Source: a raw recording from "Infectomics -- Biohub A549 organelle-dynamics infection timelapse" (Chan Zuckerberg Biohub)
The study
Live A549 human lung adenocarcinoma cells carrying fluorescent reporters were imaged in 3D over time on Mantis, a combined label-free and light-sheet fluorescence microscope, in three conditions: uninfected, dengue virus (MOI 5) and Zika virus (MOI 5). There are 81 fields per condition, one well each; seeding density is listed as 200000 cells.

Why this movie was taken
It is one field of the uninfected control (no virus or vehicle added), part of a collection made to record cell and organelle dynamics with and without infection. It was not picked for any event and may be uneventful. Left: fluorescence, green = CAAX-mScarlet (plasma membrane), magenta = H2B-IFP (nucleus). Right: label-free phase of the same field, one plane. There are 11 frames, 120 min apart, from 5 h to 25 h after the other wells were infected (taking the archive's hours post perturbation as the first frame); 0.260 µm per pixel. Fluorescence is a projection that may not span the full cell depth, shown with gamma 0.7 and fixed contrast; the brightest parts can saturate. Bleaching, drift and focus are not corrected. Fields of one well can overlap, so they are not independent replicates.

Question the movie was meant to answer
How do the shape, arrangement, membrane and nuclei of uninfected A549 cells look over this period, as a reference for the infected wells?

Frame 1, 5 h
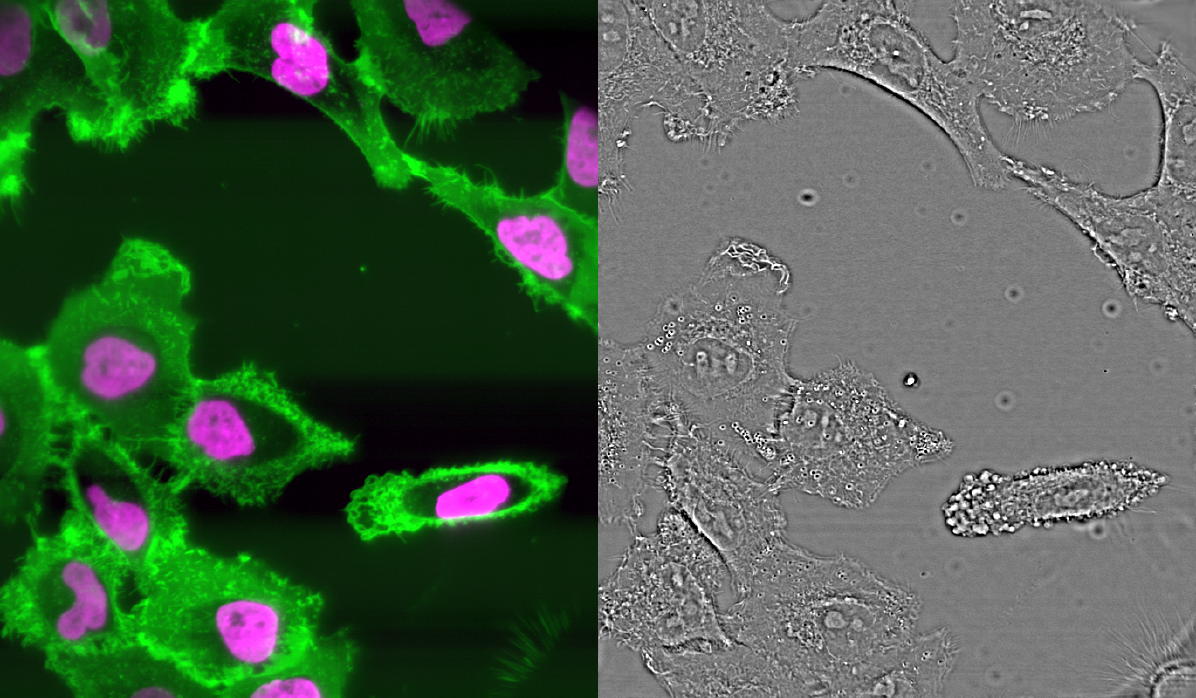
These are A549 cells, a lung adenocarcinoma line that adheres, crawls and divides as loosely joined epithelial sheets. The prenylated CAAX tag anchors mScarlet to the inner face of the plasma membrane, so it reports cell edges, protrusions and contacts, while H2B-IFP marks chromatin. With no virus added, the series asks how much shape change, movement and division these cells show on their own, as the baseline for judging dengue or Zika effects.

At 5 h the culture is subconfluent: two groups of spread cells face each other across bare substrate. Short membrane spikes, probably filopodia and retraction fibres, fringe many free edges, and cells in the upper group span smooth concave arcs, which suggests contractile tension between adhesions. Most nuclei are in interphase, with H2B-poor patches that probably correspond to the nucleoli seen in phase; some are indented or lobed, as is common in cancer lines. Ring-like granules, possibly lipid droplets or lamellar bodies, cluster in a few cells.

One isolated cell is narrow, with rounded blebs crowding one end and a bright, compact nucleus. It may be migrating by blebbing, re-spreading after division, or stressed; later frames should tell. At the lower right corner, fibres radiate from a rounded cell, possibly one entering mitosis.

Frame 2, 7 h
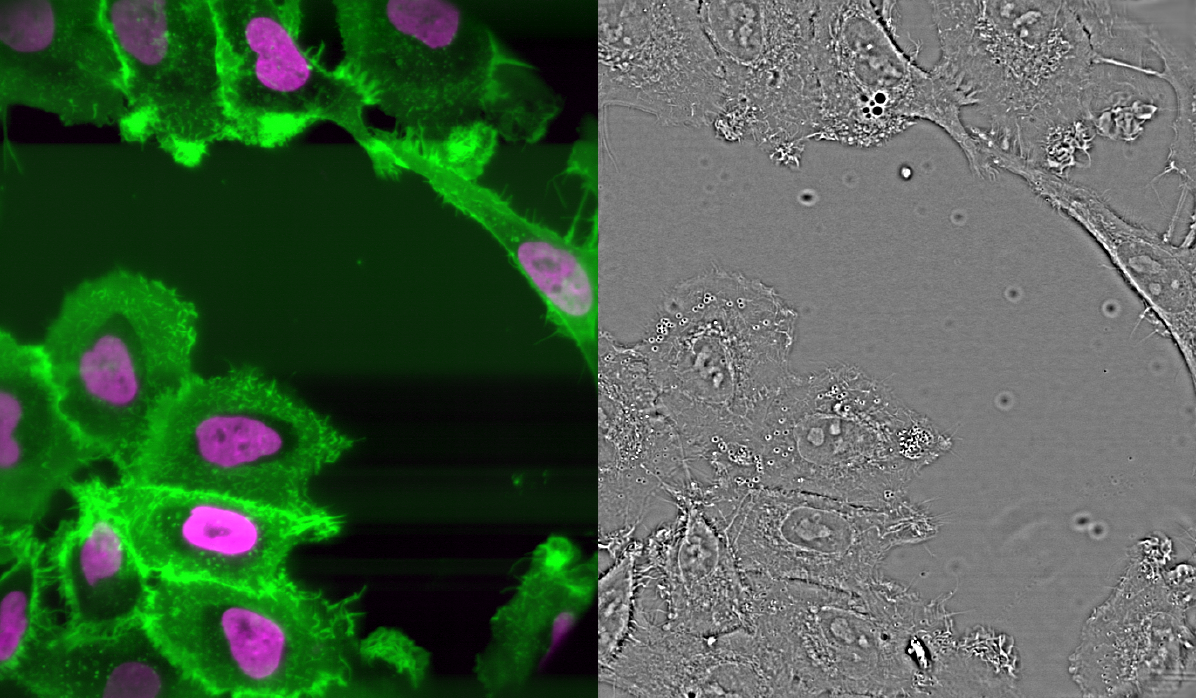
The isolated cell most likely crossed the bare substrate to join the lower group, its nucleus moving about 66 µm in 2 h. Its former site is empty, and an unusually H2B-bright nucleus now sits in a newly wedged cell between two spread neighbours. The crossing itself fell between frames, so the match rests on that nucleus, on a similar single elongated nucleolus in both frames, and on the lack of any other obvious source. The blebbed end at 5 h faced this group, which favours bleb-rich migration over dying, and the cell has since flattened, lost most blebs and formed membrane-rich contacts. Its clear nucleolus rules against mitotic condensation; the brightness may reflect reporter level or nuclear thickness, and its display is saturated in both frames.

In the upper group, free edges now bear clumped ruffles, while one cell is drawn into a thin strap toward its elongated neighbour, as expected under tension. Large round vacuoles beside its nucleus may be macropinosomes.

A spread, ruffled cell now occupies the lower right corner; it may be the rounded one re-spread, but no division is visible.

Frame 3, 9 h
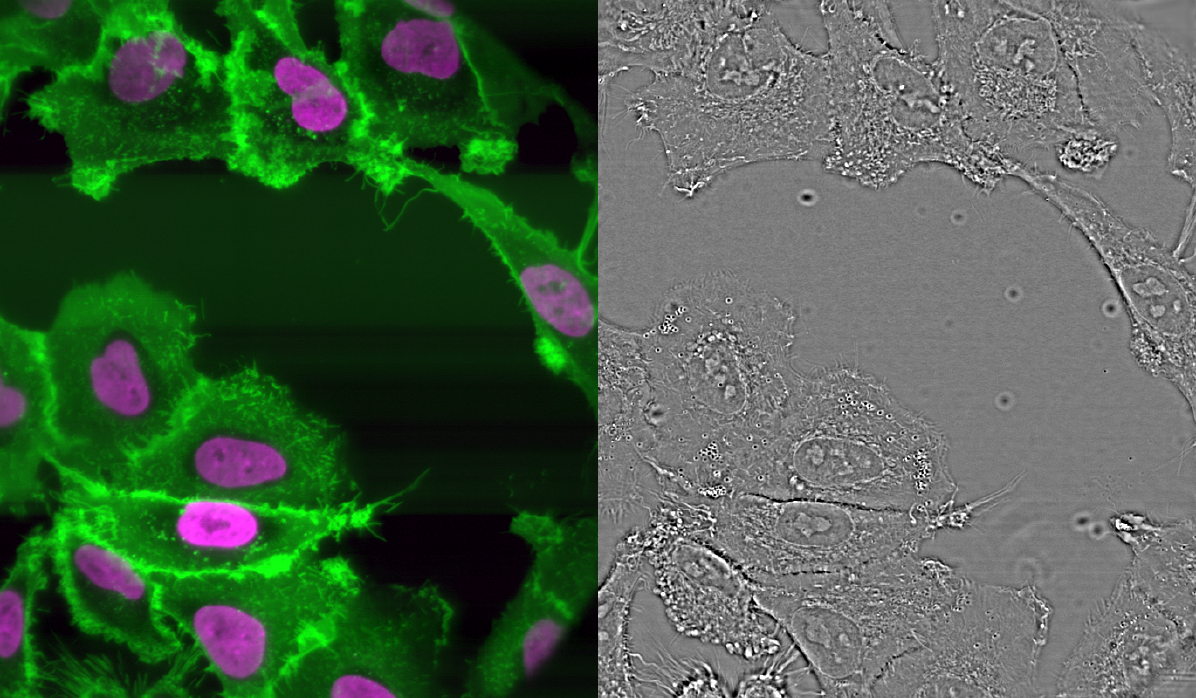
The upper group has moved into the bare gap by crawling. Its nuclei shift about half a nuclear length with the free edge, while specks on the substrate stay put, so drift cannot explain it. The edge moves as ruffled corners with smooth concave arcs between them, probably actin-driven protrusion alternating with contractile cables.

The strapped cell has shortened its strap, bringing its body toward its elongated neighbour. Its nucleus keeps the deep notch already present at 5 h, so the pull need not have caused it. Its large vacuoles are gone from the phase plane; this fits transient macropinosomes, though they could be out of focus. Long curled membrane threads left at the junction are probably retraction fibres.

In the lower group, a cell at the lower left edge is probably completing division. Where one spread cell with a dim H2B nucleus lay at 7 h, two rounded bodies sit side by side in phase, with dense retraction fibres running from them across newly bared substrate; their chromatin is out of view. The cell above them has a beaded, contracted margin. The highest cell barely advances, while a ruffle lower down has broadened into a thin lamella with its nucleus entering view. The H2B-bright nucleus remains bright and uncondensed.

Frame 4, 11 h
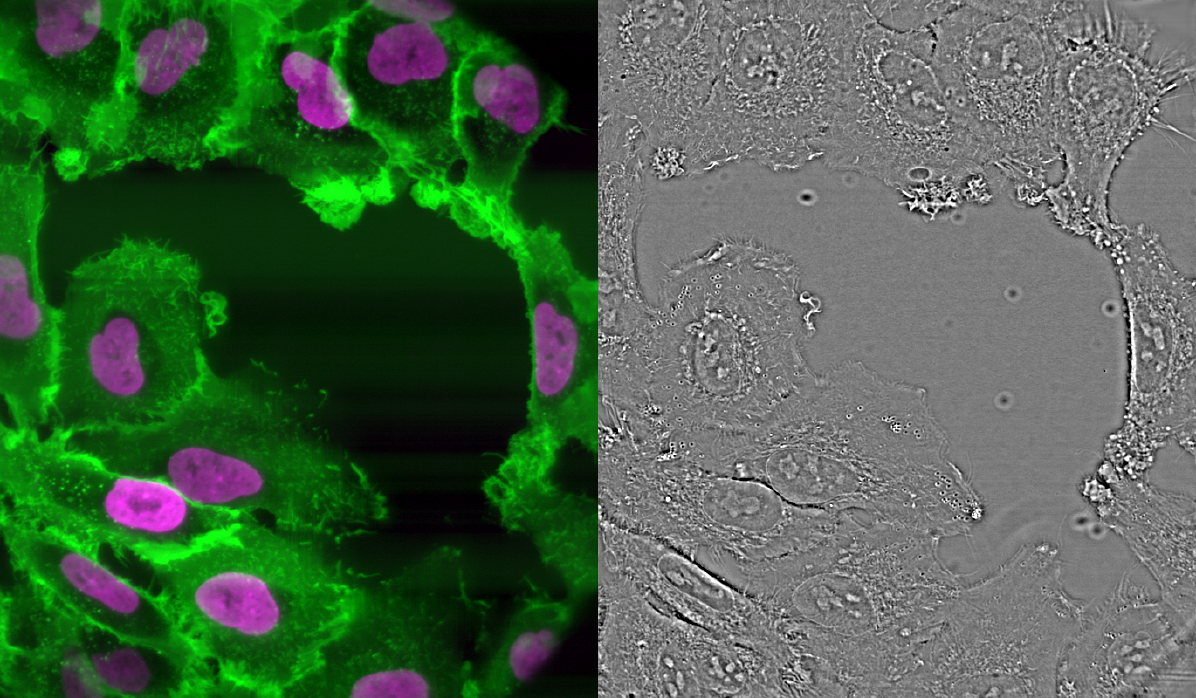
The cells have now nearly ringed the bare patch, mainly because flanking cells moved in rather than because the facing fronts advanced. At the left, a cell that probably climbed about 27 µm from the lower group meets the upper group. At the right, the elongated cell has traded its thin strap for broader, ruffled contacts with an incoming upper cell and a lower neighbour. Its smooth concave edge suggests tension shared along this chain. The upper front has hardly advanced, so its earlier progress was not steady.

In the lower group, the H2B-bright cell withdrew its spiked tip and slid about 20 µm away from the gap, while the neighbour above spread a thin lamella across the vacated ground. Such sliding implies contacts that remodel easily. The highest cell extended about 9 µm, its smooth lamella becoming spiky; the curled membrane beside it may be a collapsed protrusion. At lower left, two dim H2B nuclei with clear nucleoli now lie side by side where the rounded pair stood at 9 h, so that division has probably finished and its daughters have re-spread over the ground bared by rounding. No condensed chromosomes are visible.

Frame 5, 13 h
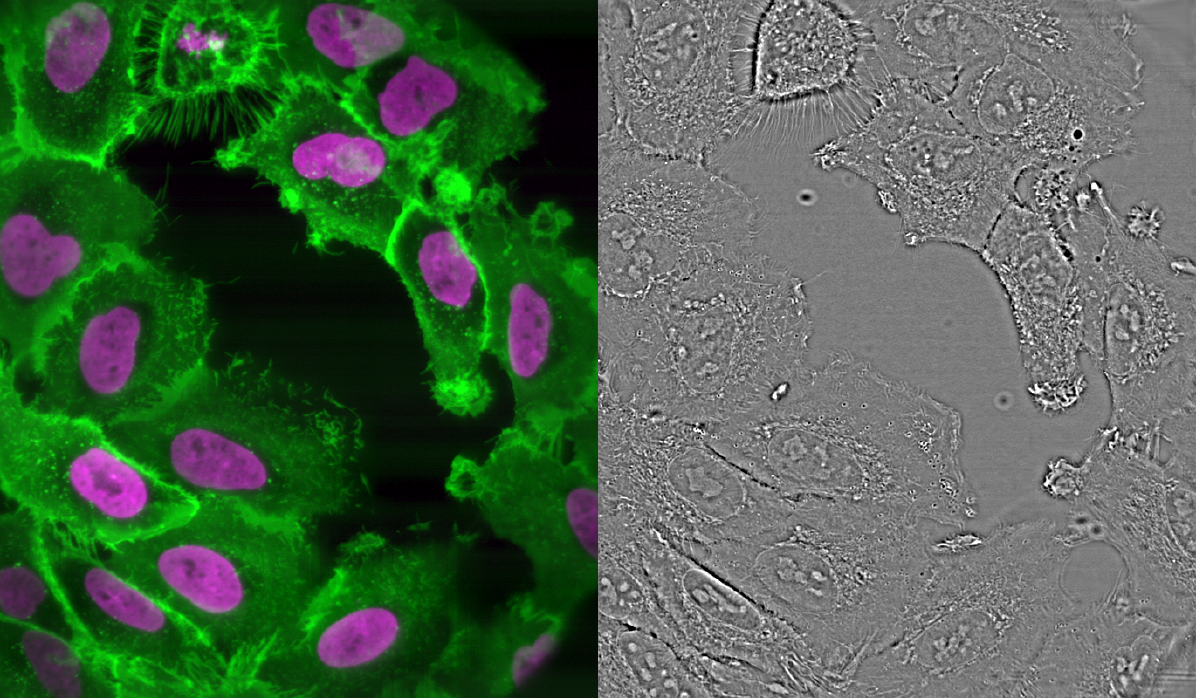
One upper-group cell is in mitosis, the first here with condensed chromosomes in view. It has rounded up, its nucleoli and nuclear outline are gone in phase, and its H2B has collapsed into a small irregular clump, most likely chromosomes in prometaphase or an unevenly viewed metaphase plate. Dense retraction fibres tether it to its former footprint, and no blebs suggest death. It probably came from the spread interphase cell nearby at 11 h. Its rounding has probably helped expose the substrate beneath those fibres.

The upper front has meanwhile advanced unevenly. The cell beside the elongated cell probably travelled about 48 µm down its inner flank, led by a ruffled tip, and the two now share a long, membrane-rich border. The lobed-nucleus cell followed by about 18 µm, its large ruffles reduced to small corner tufts. At the left, another cell spread a thin lamella inward, so the gap narrows mainly from its sides and top. The lower front barely moved, although the H2B-bright cell slid about 11 µm farther away.

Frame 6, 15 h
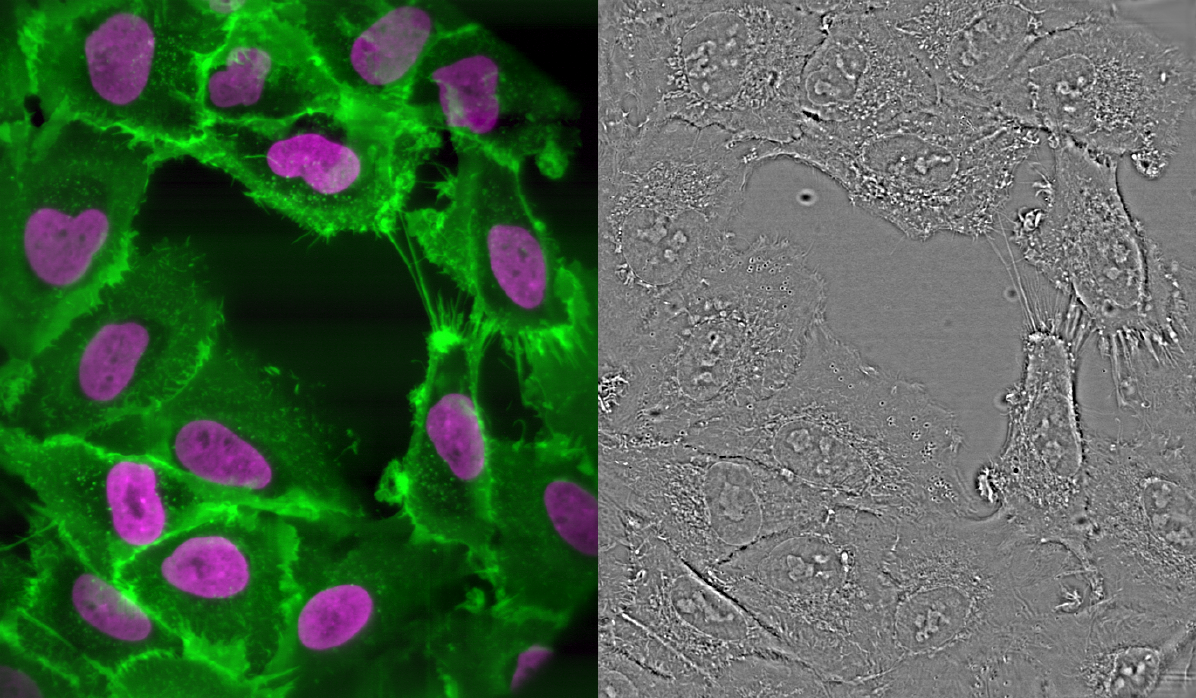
The right flank of the gap has been remodelled by neighbours sliding past one another. The cell that was crawling down beside the elongated cell has most likely broken free of the upper group and reached the lower one, its nucleus moving about 43 µm. The stretched membrane fibres running from its narrow rear back to the lobed-nucleus cell support that path, as does the matching pattern of nucleoli in each of the two nuclei. Meanwhile the elongated cell's nucleus moved about 17 µm the opposite way. The withdrawn end left a brush of retraction fibres and newly bare substrate, so their long shared border was a transient contact.

The mitotic cell has probably divided. Near its former site lies a spread cell with a small, indented interphase nucleus and nucleoli visible in phase. A sister may be the nucleus just cut off at the upper edge, but cytokinesis fell between frames. Spread cells have re-covered the substrate exposed by rounding, and a smooth concave edge there suggests renewed tension. The lower front again scarcely moved.

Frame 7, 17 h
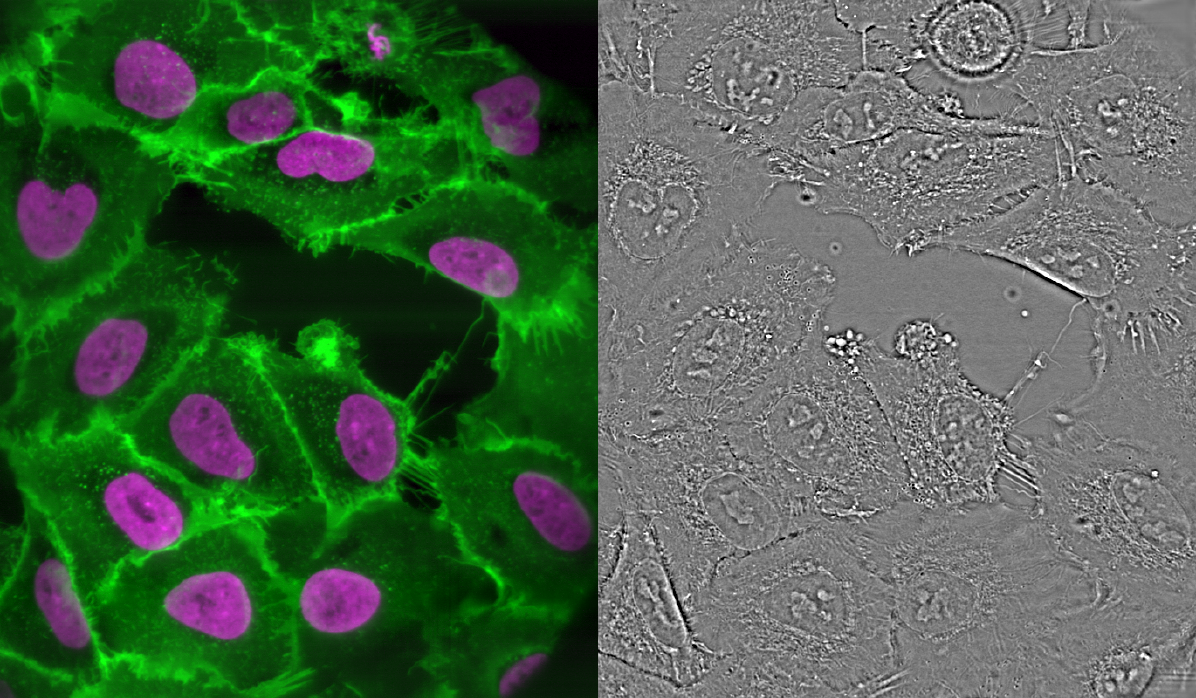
The freed cell has settled into the lower group, moving its nucleus about 23 µm sideways and changing from a narrow, tethered strip into a spread cell. It now shares a long, membrane-rich border with the cell whose thin lamella lay there at 15 h. That lamella has evidently withdrawn or been overlapped. Retraction fibres on its trailing side and a ruffled lobe facing the gap suggest it has repolarised.

The formerly elongated cell has swung round to join the lobed-nucleus cell along the upper front. Its nucleus turned with it, and its smooth concave edge suggests contractile tension. With a thin sheet also spreading on the right flank, neighbours are closing the gap by rearranging.

A second upper-group cell has entered mitosis. It was in interphase at 15 h; now it is round in phase, with a small, irregular H2B clump, probably in prometaphase or metaphase. Retraction fibres mark newly bared substrate nearby. The presumed daughter of the first upper-group mitosis keeps a small interphase nucleus.

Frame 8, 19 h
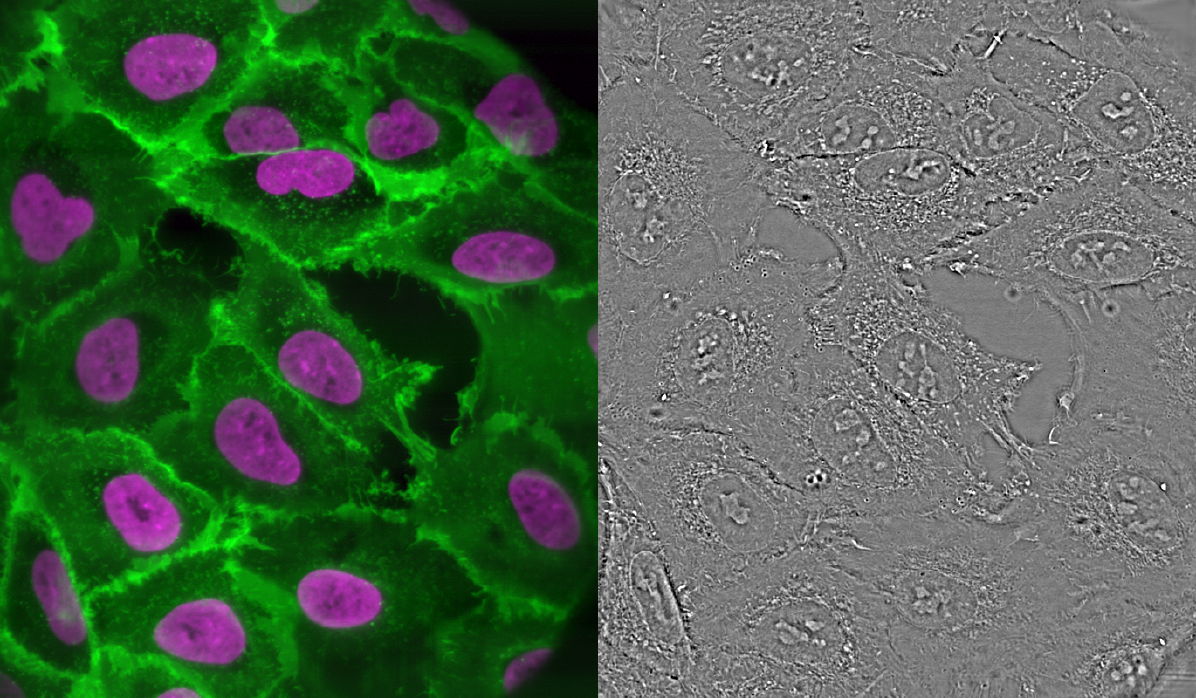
The freed lower-group cell has bridged the gap, splitting the bare patch in two. Its nucleus moved about 22 µm up and to the left, and a broad lamella now meets the lobed-nucleus cell. The ruffled lobe seen at 17 h faced this way, supporting repolarisation. Its rear paid for the advance: the attachment thread is gone, fibres and curled membrane trail from the cell, and substrate lies newly bare behind it. Its neighbour's nucleus shifted about 12 µm toward the vacated ground, so the two nuclei drew together across their still membrane-rich border, perhaps by crawling or being pulled. The left cell's lamella and, more slowly, the right-flank sheet also narrowed the patch.

The second upper-group mitotic cell has probably divided. The rounded cell is gone, and a compact cell with a small, indented nucleus and visible nucleoli lies about 24 µm away. A nucleus newly visible at the upper edge may be its sister, but cytokinesis again fell between frames. Spread cells have re-covered the site, and no condensed chromosomes remain.

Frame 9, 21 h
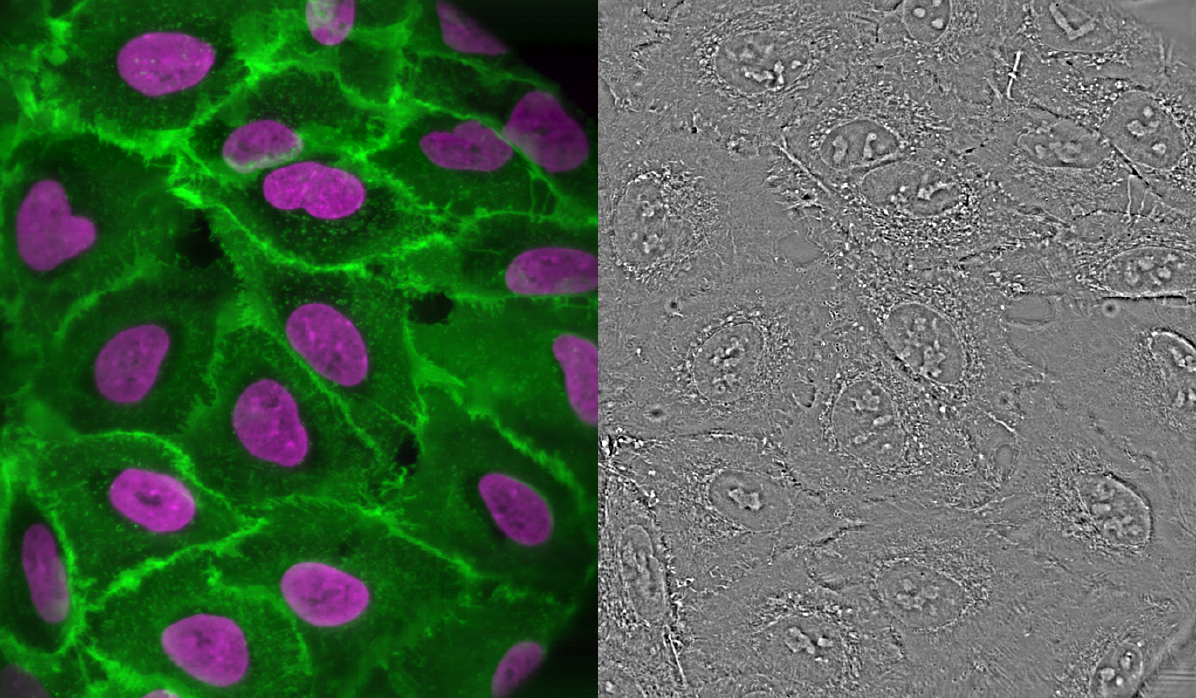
The monolayer is now nearly closed, because cells on both sides of the bridge spread into the bare ground until their edges met. The bridging cell broadened its free side by roughly 6–10 µm while its nucleus moved only about 7 µm, so it has shifted from travelling to spreading. From the right flank, the thin sheet covered more of the remaining ground, advancing up to about 17 µm, and a nucleus now entering at that edge probably belongs to it, its body following its lamella. The retraction fibres and curled membrane behind the bridging cell have mostly given way to a shared border.

Three small holes remain, without a bright, smooth membrane rim. That fits lamellipodial crawling more than a purse string, though CAAX does not report actin.

Rearrangement continues in the upper group: the formerly elongated cell's nucleus shifted about 13 µm outward, and the compact nucleus beside the lobed one probably moved about 17 µm. No mitotic chromosomes are visible.

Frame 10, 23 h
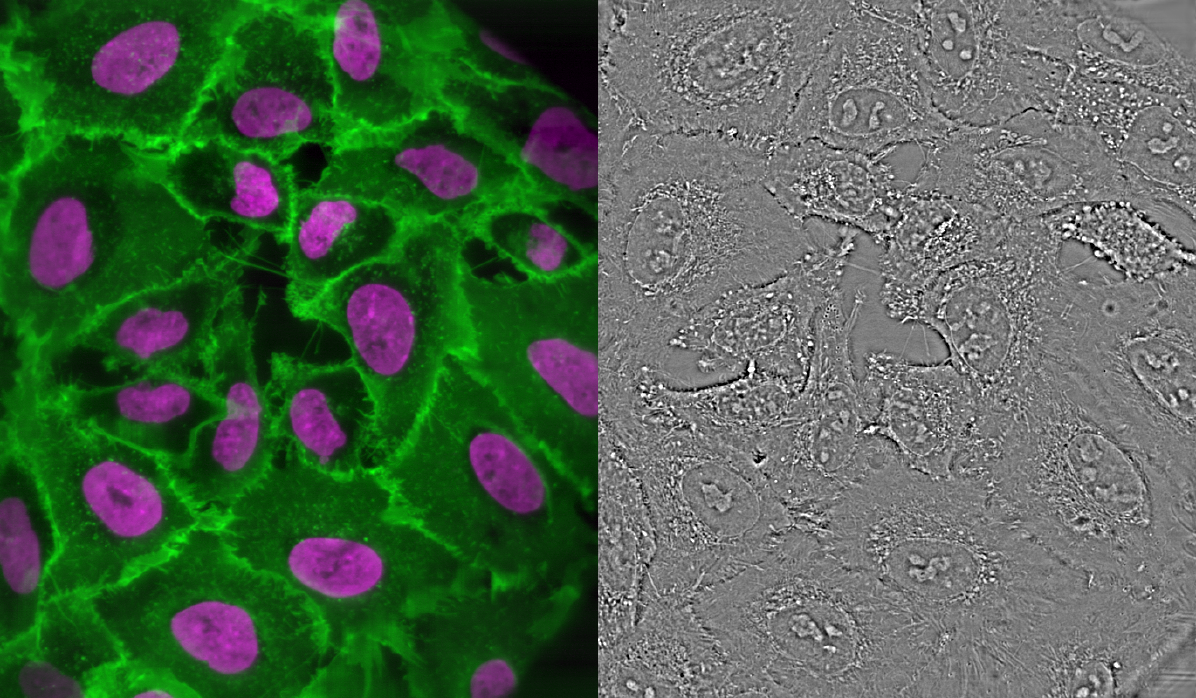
Three adjacent cells around the closed gap have most likely divided since 21 h. The lobed-nucleus cell, the left cell and the bridging cell's lower neighbour have each been replaced by two cells with small interphase nuclei, about 18–21 µm apart and flanking the parent's former position. This pairing fits division better than six cells crawling in, though mitosis and cytokinesis fell between frames. The formerly elongated cell is probably a fourth: its large nucleus at the right edge has given way to a compact, granular cell with a nucleus about a third as large, its sister presumably out of view. This clustering could reflect shared cell-cycle timing or chance.

Division has reopened the sheet. Rounding probably pulled the parents off their wide footprints, and the daughters, still compact and granular in phase, have yet to re-spread. Thin membrane threads, probably retraction fibres, cross the bare substrate. The bridging cell's nucleus moved about 14 µm away from the largest hole, perhaps because lost neighbour contacts rebalanced tension.

The right-edge cell has a beaded, bleb-like margin but an intact nucleus, more like mitotic exit than death. One lower daughter carries a small H2B-positive body at its nuclear pole, perhaps a bleb or micronucleus.

